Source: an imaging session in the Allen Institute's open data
# Two depths of layer 2/3 answer the same picture differently

When drifting patterns filled the screen in front of this mouse, the excitatory cells 250 µm below the surface of its primary visual cortex raised their summed activity by 85% on average. The cells 100 µm above them raised theirs by 8%. Yet the upper cells signalled a pattern's orientation and stripe width about as well. Their total barely moved because a small, very active minority fell quiet just as the others began to fire. At that depth, the typical picture mainly changed which cells were active.

The two depths also parted ways when the mouse ran, and they favoured different stripe widths. All three differences recurred at each of four cortical sites. They come from one session in one animal, but they suggest that "layer 2/3" hides a substantial change in function over a tenth of a millimetre.

## The circuit and the experiment

Layer 2/3 pyramidal cells combine visual input, much of it relayed from layer 4, with signals from their neighbours and from other cortical areas. Other work shows that this mixture changes with depth. Lower cells receive more input from layer 4, while upper cells gather excitation from a wider horizontal territory (Weiler et al., 2022). In anaesthetised mice, the share of cells responding to gratings nearly doubles between layer 2 and layer 4 (O'Herron et al., 2020).

Here a four-month-old female mouse expressed the calcium indicator GCaMP6f in excitatory cells of the Cux2 line. In this Allen Institute OpenScope session, a two-photon microscope followed 777 cell bodies for 68 minutes, about 11 times a second. Of these, 380 "upper" cells lay near 150 µm and 397 "deeper" cells near 250 µm. Each site was imaged at both depths, and the sites viewed parts of the screen up to about 70° apart. "Activity" below means firing as estimated from calcium, in relative units.

The mouse had no task and could run on a disc. It first saw small striped patches at 81 positions. It then saw 100 different large gratings, varying in orientation, stripe width and drift rate, 15 times each. Each lasted one second, with 1.25 seconds of grey between them. The mouse ran during 534 gratings, in a few long bouts and typically at 35 cm/s, and sat still during 835. Responses preceded the logged stimulus times by one second throughout, so onsets are placed that much earlier, leaving absolute timings uncertain by about a tenth of a second.

The basic properties were ordinary. Some 71% of cells were tuned, meaning that they reliably told gratings apart, and 36% were sensitive to patch position. A typical tuned cell reached half its best response, measured on separate trials, for only about seven of the 100 gratings.

## A minority of cells is most active on a blank screen

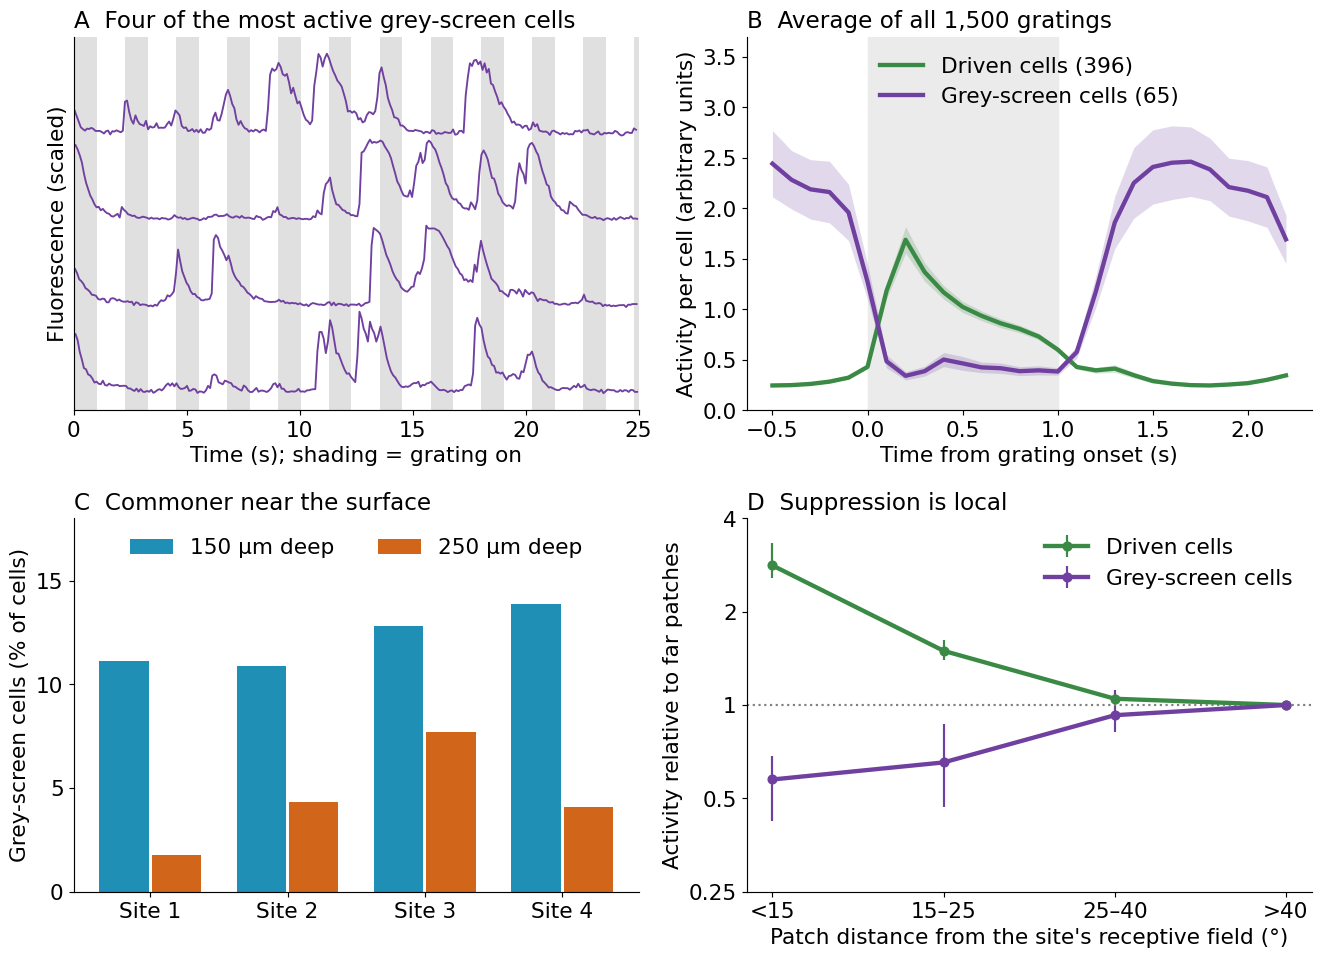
Averaged over all gratings, 396 cells were driven and 65 were suppressed, forming the two ends of a continuous range. The suppressed cells, called grey-screen cells here, burst during the gaps between gratings and faded when the next one appeared (panels A and B). The typical one fell to a quarter of its grey-screen activity. The group shut down within about 0.2 seconds and recovered about 0.4 seconds after the grating ended. Every one of the 100 gratings held its pooled activity below the average on grey.

Grey-screen cells made up 12% of upper cells and 5% of deeper cells, and they were commoner in the upper plane at every site (panel C). They mattered far more than their numbers suggest. The 47 upper ones produced 54% of the activity recorded at that depth while the screen was grey, partly because suppression is easiest to detect in active cells. Without grey-screen cells, gratings raised summed activity about 2.2-fold at both depths. This minority therefore accounts for the gap between 8% and 85%.

The cancellation held only on average. At individual upper sites, gratings changed the total by anything from −18% to +43%. The coarsest stripes raised the upper total by 66% and the finest lowered it by 20%, whereas every stripe width raised the deeper total by at least 70%.

The suppression is a property of the cells. Those identified on half of the trials were all suppressed on the other half. Removing the glow of the surrounding axons and dendrites, the neuropil, can create false suppression, but all 65 cells also made fewer large calcium jumps during gratings in their uncorrected fluorescence. The group was suppressed both in the running mouse and in the still one.

Cells suppressed by contrast are known in the visual system, usually at 1–5% of the population. In mouse visual cortex they are mainly associated with VIP interneurons, and were rare in the excitatory lines surveyed by Millman et al. (2020). That study also found that strong contrast recruits somatostatin interneurons, which inhibit pyramidal cells. A likely explanation here is that grey-screen cells receive steady excitation and share in the inhibition that any grating evokes, without enough visual excitation to offset it. No interneurons were recorded, so this is an inference.

## A small patch in the right place suppresses many of them

A cell might go quiet because a large stimulus startles the animal or shifts the state of the whole cortex. The small patches argue against this as the whole explanation (panel D above). A patch within 15° of a site's receptive field centre, the spot its cells view, raised the typical driven cell's activity 2.8-fold over that seen with distant patches. The same patch cut the typical grey-screen cell to 0.58 of its level. The effect had nearly vanished beyond 25°. Many of these cells thus have a receptive field shaped like a hole, lying where their neighbours are excited.

The group was not uniform. Nearby patches reliably suppressed 25 of the 65 cells but reliably excited eight. Those eight may be conventional cells that like small stimuli and are silenced when a pattern also covers the surround.

Nor was the activity on grey just a rebound from the preceding grating. The session ended with a minute of blank screen, through which the mouse ran, and the group stayed about as active as in the short gaps. Running raised the median grey-screen cell's activity on grey 1.6-fold, while leaving the typical other cell unchanged at 1.03-fold. Here too the group was split: running reliably enhanced 31 of the 65 cells and reliably weakened 17.

A cell that is excited by running and inhibited by local visual motion would report that the animal is moving while its part of the scene is not. Cortical responses of that kind have been read as prediction errors, although ordinary tuning combined with running can produce them (Muzzu and Saleem, 2021). The screen never followed this mouse's movements and showed no stationary patterns, so that role is a guess, and one that could fit at most about half the group. The cells might equally signal a featureless region, or prefer contrasts fainter than the 80% used here.

## Running amplifies the deeper cells and splits the upper ones

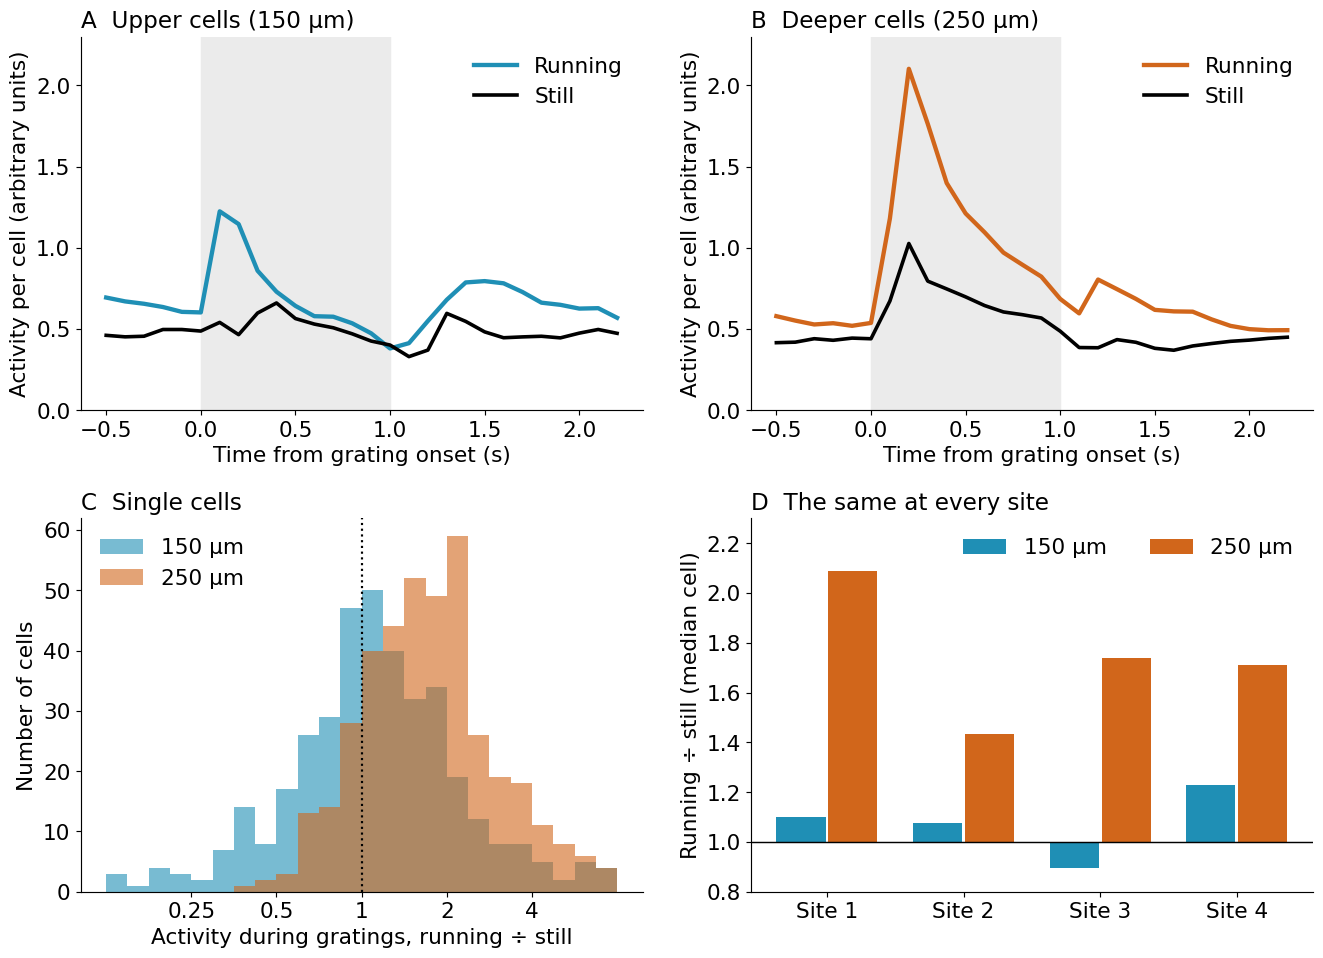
Running is known to strengthen responses in mouse visual cortex (Niell and Stryker, 2010). In this mouse, that description fitted mainly the deeper cells. For the same gratings, the median deeper cell was 1.69 times as active during running as during stillness. The median upper cell was only 1.10 times as active (panels C and D).

The small upper figure conceals opposing effects. Running reliably enhanced 28% of upper cells and reliably weakened 19%. Among deeper cells it enhanced 56% and weakened under 4%, close to the 2.5% expected by chance. Each cell tended to keep its own relationship to running, with a rank correlation of 0.68 between the first and second halves of the grating series. The depth difference held among equally noisy cells, among driven cells alone, and without neuropil correction.

The depths differed most in how long the boost lasted (panels A and B). In the first 0.3 seconds of a grating, running doubled summed activity at both. In the last half-second, the deeper cells kept a 1.6-fold advantage while the upper cells had fallen back to 1.1-fold. One possible mechanism is that running strengthens the ascending input to both depths, and that inhibition then catches up more completely near the surface.

The boost behaved more like a change of state than a speedometer. Summed deeper activity was 1.7 times its resting level at 5–20 cm/s and only 1.8 times above 45 cm/s. Arousal could produce this pattern, and without pupil measurements it cannot be separated from locomotion.

## Both depths become more informative during running

It would be natural to conclude that the deeper cells carry a far better picture, but the two depths were closely matched overall. From a single presentation, the activity of 380 upper cells identified which of 20 combinations of orientation and stripe width had appeared on 75% of held-out trials in the still mouse, and on 91% in the running mouse. The same number of deeper cells scored 74% and 89%. Chance was 5%. Other ways of reading out the activity gave the deeper cells the larger gain from running, but both depths always improved.

The similar totals hid different strengths. Averaged over running and stillness, upper cells identified the two coarsest stripe widths and their orientation on 95% of trials, against 82% for deeper cells. For the two finest the order reversed, at 70% against 84%. Deeper cells also told the five drift rates apart better, on about 65% of trials against 55%.

So a weak average response did not mean a poor signal. Part of the benefit of running may come from a steadier background. In the still mouse the neuropil flickered, and its fluctuations faster than 2 Hz had 1.5 to 4.6 times the power seen during running, depending on the plane. Brain movement would predict the reverse. The flicker probably reflects the synchronised cortical activity of quiet wakefulness. Its decline could help both depths, though this session does not establish that link.

## Deeper cells add fine detail

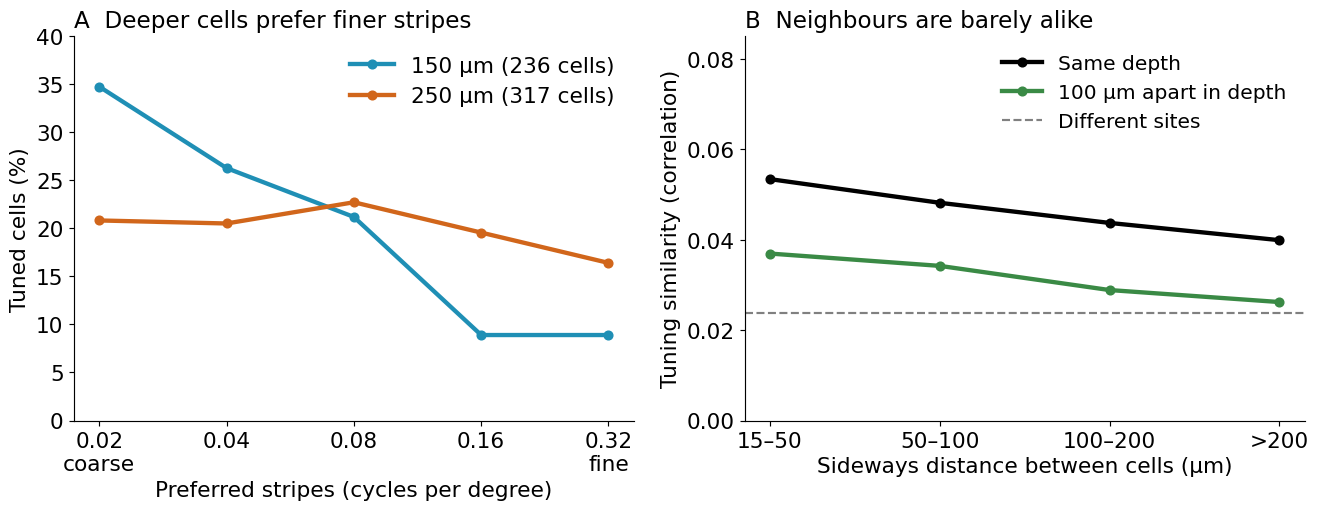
Upper cells leaned towards coarse patterns, while deeper cells covered the tested range almost evenly (panel A). The two finest gratings, 0.16 and 0.32 cycles per degree, were preferred by 36% of tuned deeper cells and 18% of tuned upper cells. The difference had the same direction at all four sites and appeared in both running and stillness. Tuned cells were also commoner at depth, at 80% against 62%.

The known wiring suggests a guess. Cells closer to layer 4 could inherit fine spatial detail from it, while upper cells that pool over a wider territory would blur that detail. One observation sits awkwardly with a simple upward relay, however. Upper cells reached half their peak fluorescence earlier than deeper cells, by about 50 ms for gratings and 30 ms for patches. For gratings the lead appeared only while the mouse ran, when the upper response was concentrated at onset. Calcium transients in deeper cells were also generally broader, so the lag may reflect longer bursts or slower calcium handling and need not mean later first spikes.

## Neighbours share a view but few preferences

Cells at one site looked at roughly the same place, yet they hardly agreed on what they liked (panel B above). A tuned cell's preferences across the 100 gratings correlated with its own, measured on separate trials, at 0.50. They correlated with those of a neighbour 15–50 µm away at only 0.053. The figure fell to 0.040 beyond 200 µm and to 0.024 between sites. That decline is reliable but tiny. Cells nearly above one another scored 0.037, so 100 µm of depth cost about as much similarity as more than 200 µm sideways. A similar cost of depth appeared between sites, so it probably reflects the two depths' different tastes. There was little sign of columns of like-tuned cells.

Trial-to-trial fluctuations were also only weakly shared. Beyond what the stimulus and running explained, close neighbours fluctuated together with a correlation of 0.029, and cells at different sites with one of 0.008. The rare pairs with closely matching preferences reached about 0.05 even at different sites, after allowing for the effect of running on each grating's response. On grey their excess vanished, at 0.010, while neighbours kept their coupling. This suggests a shared change in gain or gaze, which would show up most in cells that answer the same stimuli, and gives little evidence for connections between distant like-tuned cells.

## Few active cells ignore the screen entirely

Judged only by grating tuning, 224 cells would count as unresponsive. Half of them proved to be sensitive to patch position, or to be consistently driven or suppressed by gratings in general. That left 111 cells, 14% of the total, with no firm visual response. They made up 19% of upper cells and 10% of deeper ones.

These cells were quiet but alive. They produced a median of 27 clear calcium transients in the session, against 66 for the rest, and running changed the activity of 44% of them. Most showed some hint of visual influence, and only 18 cells failed every individual test. Many may be narrowly tuned cells whose stimulus never came, since each orientation drifted in only one direction and no natural images were shown. Cells that never fired would largely have escaped detection, so the true silent fraction may be higher.

## Fast, coarse gratings make the mouse brake

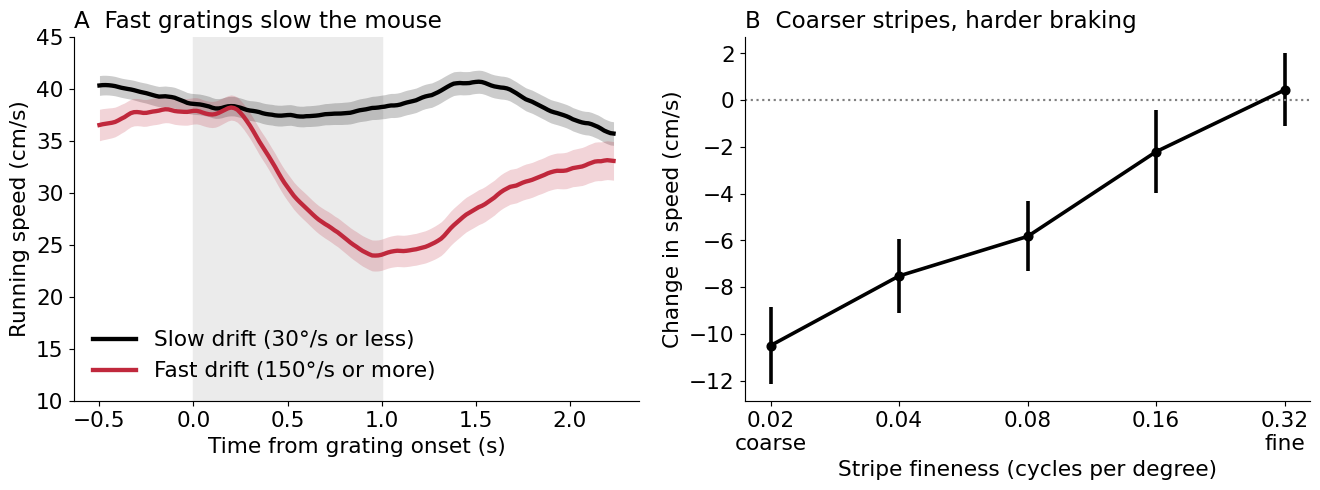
Although nothing was asked of it, the mouse reacted to what it saw. When a grating drifting at 150° per second or more appeared during a run, the mouse lost 12.6 cm/s from a starting speed of 37 cm/s within about a second. Gratings drifting at 30° per second or less cost only 1.5 cm/s (panel A). The two courses had separated by about 0.4 seconds. Speed fell by more than half on 36% of fast trials and 11% of slow ones, and braking was as strong in the second half of the series as in the first. The fast gratings were mostly also the coarse ones. Braking grew steadily with stripe width (panel B), which predicted it better than the number of stripes passing per second, so speed alone may not be the trigger.

Sudden light is known to arrest running through a projection from layer 5 of visual cortex to the superior colliculus (Liang et al., 2015, reviewed by Ito and Feldheim, 2018). One might therefore expect stronger cortical responses to bring harder braking. Yet summed layer 2/3 activity was 21% lower for the fast gratings than for the slow ones. Once more the depths differed: the deeper total was 39% lower, while the upper total was 15% higher. Across repeats of the same grating, a larger initial response went with slightly less braking, with a correlation of 0.16, perhaps because running itself strengthens responses.

The upper cells' advantage came from one site. It viewed the highest part of the screen, favoured coarse stripes, and was 48% more active for the fast gratings, entirely through its upper cells. The brake may therefore draw on a particular part of the visual field, on layer 5, or on the colliculus's own retinal input. These remain guesses. As with the grey-screen cells, the total amount of layer 2/3 activity was a poor guide to what the visual system had registered.

